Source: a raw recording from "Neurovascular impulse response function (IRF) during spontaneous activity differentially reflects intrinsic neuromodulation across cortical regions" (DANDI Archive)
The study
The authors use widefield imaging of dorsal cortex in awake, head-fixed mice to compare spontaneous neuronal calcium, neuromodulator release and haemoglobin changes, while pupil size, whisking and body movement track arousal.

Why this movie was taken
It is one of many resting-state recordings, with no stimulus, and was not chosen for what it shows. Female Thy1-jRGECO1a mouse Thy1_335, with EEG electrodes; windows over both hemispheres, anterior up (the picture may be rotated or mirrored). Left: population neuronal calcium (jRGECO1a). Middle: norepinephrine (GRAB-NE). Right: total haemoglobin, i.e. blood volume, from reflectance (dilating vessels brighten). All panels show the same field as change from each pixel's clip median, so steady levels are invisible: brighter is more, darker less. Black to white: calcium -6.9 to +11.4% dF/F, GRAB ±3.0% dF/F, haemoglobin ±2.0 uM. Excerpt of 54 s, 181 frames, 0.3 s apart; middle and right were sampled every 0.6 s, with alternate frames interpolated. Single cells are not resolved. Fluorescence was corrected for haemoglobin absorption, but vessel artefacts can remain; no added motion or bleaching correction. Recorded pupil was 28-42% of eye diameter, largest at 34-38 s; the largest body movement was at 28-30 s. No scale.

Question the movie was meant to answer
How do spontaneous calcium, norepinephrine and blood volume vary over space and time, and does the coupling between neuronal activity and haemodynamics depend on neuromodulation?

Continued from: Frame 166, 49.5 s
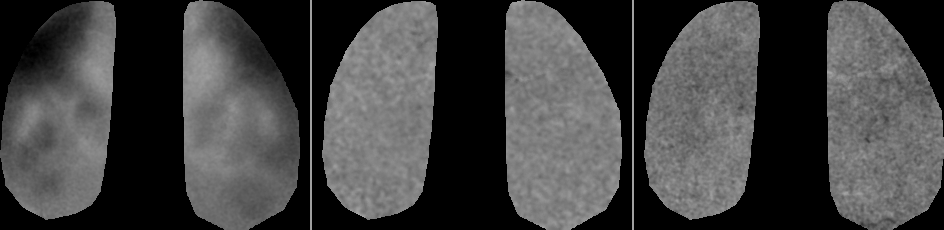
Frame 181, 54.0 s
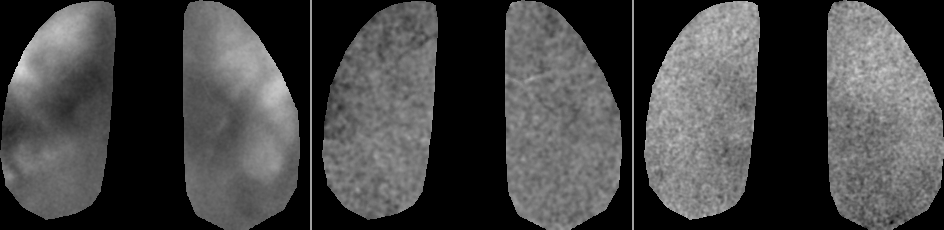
Anterolateral pyramidal populations swung from deep silence into a paired burst, and their vessels followed both. They were quiet on both sides at 49.5 s, silent again at 50.7 to 51.0 s over a larger area in one hemisphere, partly recovered at 52.2 s and low again at 52.8 s. At 53.1 s the silent territories burst on both sides, strongest on that side, together with lateral cortex. The burst shrank toward one anterior margin by 53.4 s, and at 54.0 s anterolateral activity is back on both sides and extends along the opposite lateral cortex, as central neurons on the first side pause. Rebound with corticocortical spread or staggered thalamic drive would fit.

At 51.6 s blood volume stayed low in anterior cortex, most on the more silent side, while recovering elsewhere, probably reduced vascular drive. It is now higher anteriorly on both sides than posteriorly, about 0.9 s after the 53.1 s burst, consistent with early dilation, though one sample cannot confirm it.

Tissue GRAB-NE stayed close to median through 51.6 s, then drifted slightly below it, while its vessels flipped from bright to dark. No norepinephrine release is evident here. This clip supports local neurovascular coupling but cannot settle its dependence on norepinephrine.

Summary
Excitatory neurons fire in regional bursts and pauses, their activity recruits arterioles to raise local blood volume, and locus coeruleus axons can modulate both through norepinephrine. Throughout the 54 s, pyramidal populations switched state within 0.3 to 0.6 s, often in mirror-image territories (left-right calcium correlation 0.83 anterolateral, 0.91 medial), probably through callosal or shared thalamic input. Lateral cortex was less matched (0.50), and one-sided bursts (9.0, 16.2 and 27.0 s) show that local circuits can act alone. Anterolateral neurons went silent at 25.5 s and burst on both sides at 25.8 s; lateral cortex followed on both sides at 27.6 s. During the largest body movement, medial, probably sensorimotor, neurons burst at 29.7 s; a branching, probably arterial network filled by 30.6 s and faded by about 33 s. A similar burst at 34.8 s preceded a blood-volume rise at 35.4 to 36.6 s. The broadest pause, at 48.6 s, spared posterior cortex, and anterolateral populations burst again at 53.1 s. Brain-wide blood-volume swings overlay these local responses. GRAB-NE changed mostly diffusely, with a raised plateau from 34.2 to 38.4 s, and its vessel signals often inverted haemoglobin.

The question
This movie answers it partly. Calcium varies fast and regionally, blood volume combines slower local responses with near-global swings, and GRAB-NE is spatially broad. With the brain-wide averages removed, local blood volume follows local calcium most strongly 0.6 to 1.2 s later (correlation about 0.33, against chance within 0.08). Single events agree: 18.3 to 19.2 s, 25.8 to 26.4 s, 27.6 to 28.2 s, and above all 29.7 to 31.5 s. Dependence on neuromodulation is not answered. GRAB-NE stayed raised for over four seconds around the pupil maximum, partly while blood volume was also high, so residual absorption alone does not explain it and norepinephrine release is plausible. It did not accompany any clear constriction. Caution comes from a control recording with a sensor that cannot bind norepinephrine: its slow swings were as large (0.37% against 0.30%) and tracked the pupil as well (0.68 against 0.62). Few comparable bursts occurred at different norepinephrine levels, and correlation alone could not establish causation.

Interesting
1. Posterior cortex escaped deep pauses behind a sharp paired border (48.6 and 49.2 s). Visual and retrosplenial areas may receive separate thalamic drive. I am fairly confident of the pattern, not of the cause. Aligning it to an area map, then recording or silencing thalamic nuclei, would test this.

2. Anterolateral neurons several times went from deep silence to a paired burst within 0.3 s (2.7 to 3.0, 25.5 to 25.8, 46.8 to 47.1 and 52.8 to 53.1 s), sometimes just after adjacent lateral neurons fired. These look like rebound from inhibition, but bursts were no more frequent after a deep pause than at other times, and overall the two areas rose and fell together rather than alternating. Confidence in rebound is low. Lagged statistics across many recordings, faster sampling and interneuron imaging would test it.

3. The presumed pial vein lost haemoglobin abruptly at 29.4 s, during movement and before the hyperaemia, and stayed low until about 43 s while the branching network filled and emptied. Early loss in draining veins at locomotion onset is known in mice and may make space for incoming blood [PMC11931294]. Confidence is moderate for the timing and low for the cause, because a lasting brain shift or focus change could produce it. Two-photon vessel diameters with motion tracking, alongside separate oxy- and deoxyhaemoglobin, would distinguish these.

